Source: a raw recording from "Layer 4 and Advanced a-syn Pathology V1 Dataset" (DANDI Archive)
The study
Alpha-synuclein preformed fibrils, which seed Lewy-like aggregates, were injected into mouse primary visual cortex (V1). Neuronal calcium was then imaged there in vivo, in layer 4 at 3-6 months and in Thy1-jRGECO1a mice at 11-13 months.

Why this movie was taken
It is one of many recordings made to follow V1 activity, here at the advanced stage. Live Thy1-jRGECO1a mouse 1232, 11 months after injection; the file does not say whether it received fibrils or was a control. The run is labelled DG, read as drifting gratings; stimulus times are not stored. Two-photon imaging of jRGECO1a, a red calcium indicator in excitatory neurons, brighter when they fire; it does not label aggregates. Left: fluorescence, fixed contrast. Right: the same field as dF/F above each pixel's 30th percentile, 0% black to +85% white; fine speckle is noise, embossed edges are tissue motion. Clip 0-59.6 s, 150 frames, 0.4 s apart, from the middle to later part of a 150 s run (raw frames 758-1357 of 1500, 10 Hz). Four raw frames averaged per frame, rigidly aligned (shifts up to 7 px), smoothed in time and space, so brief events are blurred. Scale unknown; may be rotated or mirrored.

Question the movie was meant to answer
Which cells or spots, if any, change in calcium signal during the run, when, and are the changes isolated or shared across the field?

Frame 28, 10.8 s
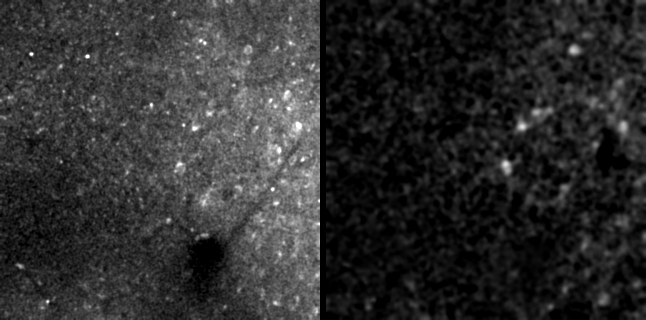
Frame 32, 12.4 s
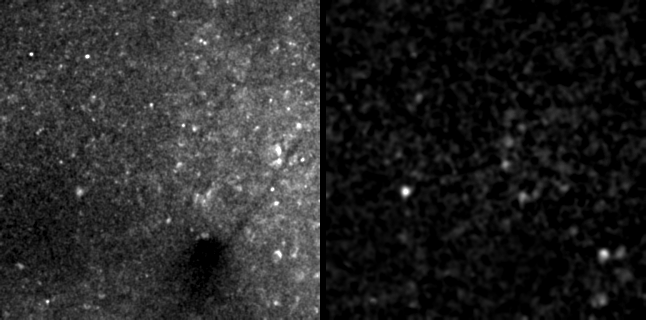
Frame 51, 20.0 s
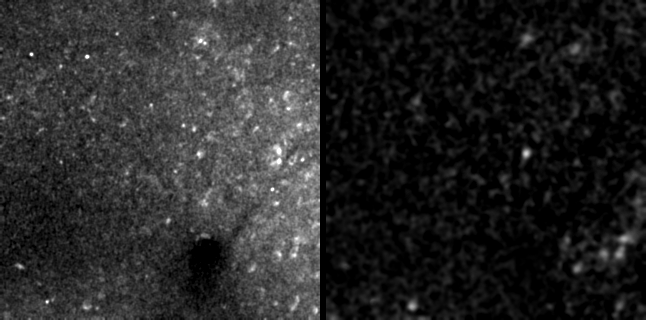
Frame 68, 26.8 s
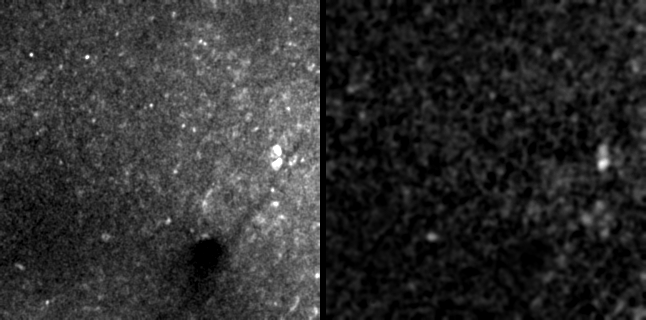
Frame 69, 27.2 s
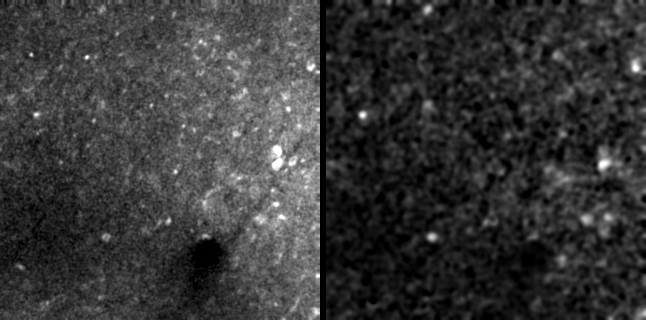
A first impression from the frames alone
The same four separated structures light up together twice, about 31 s apart. At 11.6 s and again at 42.4 s the frames show signal in four matching places: the central cell, its upper neighbour, the spot beyond the two-lobed body, and a spot nearer the gap. The notes follow these mostly one by one, and only mention weak spots around the central cell. Sharp points are steady at both times, and the two-lobed body is below baseline the first time but raised the second, so a single repeated focal position explains this poorly. Inference: this may be a recurring ensemble sharing input or tuning, or several processes of one branching neuron. At 6.8 s the central cell and the spot beyond the body are active without the full set, so membership may be partial.

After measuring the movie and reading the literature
Three scattered V1 spots repeatedly brighten together
In one recording of a mouse's visual cortex, three separate spots, probably neurons, brightened together at three of the central cell's five clear events, far more than chance; whether the gratings or the brain's own activity drove them could not be tested, and such groups are already well known.

Some tests could not be run or went against the reader. Stimulus direction per event is not stored, only 60 of 150 s were available, and the same cells could not be found in 2 other recordings of this mouse. The four named places never all passed threshold together (0 frames).

What is seen: the central cell, its upper neighbour, the spot beyond the two-lobed body and the spot near the gap all rise at 11.6 and 42.4 s, by 34-89 %, while sharp points barely change. Central cell, upper neighbour and gap spot form the firm core (r 0.64-0.83), with a blob left of the central cell (r 0.81). The spot beyond the body is loosely coupled. The core is jointly active in 3 of 5 clear events of the central cell: the two claimed ones and 14.4 s, which the reader missed. At 6.8 s the core is incomplete and at 35.6 s the central cell is alone. Outside the members, the two claimed events have unlike patterns.

The coincidence is more than noise. Ten joint frames compare with a mean of 0.16 in shifted traces. Moving partners by 4 or 8 s leaves at most 3, and by 1.2-3.2 s at most 5, so neither a slow bout nor a shared 4 s rhythm explains it; the field as a whole holds 3 trios against at most 2 in 500 shifts. Correlations survive removal of brightness, focus, shift and population mean. Against: with both claimed events left out, the upper neighbour's correlation drops to 0.31, and three events are few.

Could processing make it? Averaging four frames and 1-2-1 smoothing blur onsets by about 0.4-0.8 s, so order within an event is unknown, but they act on each pixel alone and cannot join distant spots. Alignment and focus are poor explanations, since steady points hold. Excerpting limits the count of events.

The cause is untested. A roughly 4 s rhythm peaks in 5 of 5 grating runs and not in 1 spontaneous run, suggesting trials. But it is individually significant in 1 of 5, spot events do not lock to it in 4 of 4 other runs, and the group's own locking is borderline (p=0.047, or 0.054 with all five events). Shared grating responses remain the leading guess at about 50 %, internal drive about 30 %. One branching neuron is unlikely for the core, since the upper spot is silent at 6.8 s, though not excluded; the left blob may be a dendrite or a blurred neighbour.

Tight trios occur in 0 of 4 other grating runs. Nearest known work, opened, is PMC8376248, on recurring V1 ensembles. Only another small instance is left as new; fibril effects cannot be assessed.

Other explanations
(a) Internal or behavioural drive, not stimulus-locked: about 30 %. For: three events within 8 s, weak 4 s evidence. Against: loose phase alignment only. A slow bout alone is not enough, since 4-8 s displacement abolishes the coincidence.
(b) One branching neuron for C-U-G: about 12 %. Against: U is 0.07 when C is 0.87 at 6.8 s; U/C varies 0.08-0.78, G/C 0.28-0.66; no joining line in difference images. Not excluded: branches can act separately and may join out of plane. For Lst with C about 50 %: a faint streak joins them, but Lst also peaks without C in 2 of 6 cases, so an out-of-focus neighbour is as likely.
(c) Focus, motion or processing artefact: about 5 %. Plane correlation at the events is 0.80-0.84 (true plane changes reach 0.46), residual shift is +0.4 and -0.3 px, trace-focus correlation -0.20 to +0.13. Small local depth changes cannot be fully excluded without a z-stack. The 11.4 s event has the lowest plane correlation of the events (0.799).
(d) Shared neuropil or brightness: about 2 %. Rings correlate 0.80-0.85 but subtracted traces only -0.06 to 0.24 with global brightness.
(e) Chance: about 1 %.
(f) Fibril effect: untestable, injection unknown.

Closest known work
Nearest: PMC8376248 (opened, passages): repeatedly coactive ensembles in mouse V1 layer 2/3, spontaneous and visually evoked, tested by circular shift. Same: recurring small co-active sets. Differs: many neurons, several sessions, known stimuli. Left as new here: only one more instance, in an aged Thy1-jRGECO1a mouse from a fibril study.
PMC6181368 (opened, passages): Thy1-jRGECO1a V1 cells respond to drifting gratings, dF/F 75th percentile 95 %. Same reporter and area; no co-active groups in the passages read.
PMC4460189 (opened, passages): correlated excitatory subnetworks in V1; common input and recurrent connection not separable. Same limit; differs in deprivation.
PMC8643497 (opened, passages): striatal fibrils raise pairwise correlation in S1 during whisking, not during stationary epochs. Differs: area, controls, group comparison.
PMC5746254 (not opened, search opening only): like-to-like V1 connectivity. PMC11015011 (not opened, search opening only): ensembles recruited or silenced by visual stimuli.

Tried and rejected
Rejected: focus or plane change, residual shift, neuropil and global brightness as the sole cause; replay of a whole pattern 31 s apart (similarity 0.02 without members); a 32 s stimulus cycle; B as a full member (0 joint frames); a slow active bout alone.
Dropped: the claim that the 4 s rhythm by itself establishes stimulus timing, after surrogate testing. Lst values of a check (automatic peak 11 px off).
Could not be run: stimulus direction per event, running or pupil, full 150 s run (only 60 s supplied), z-stack, same cells in other sessions (registration failed).

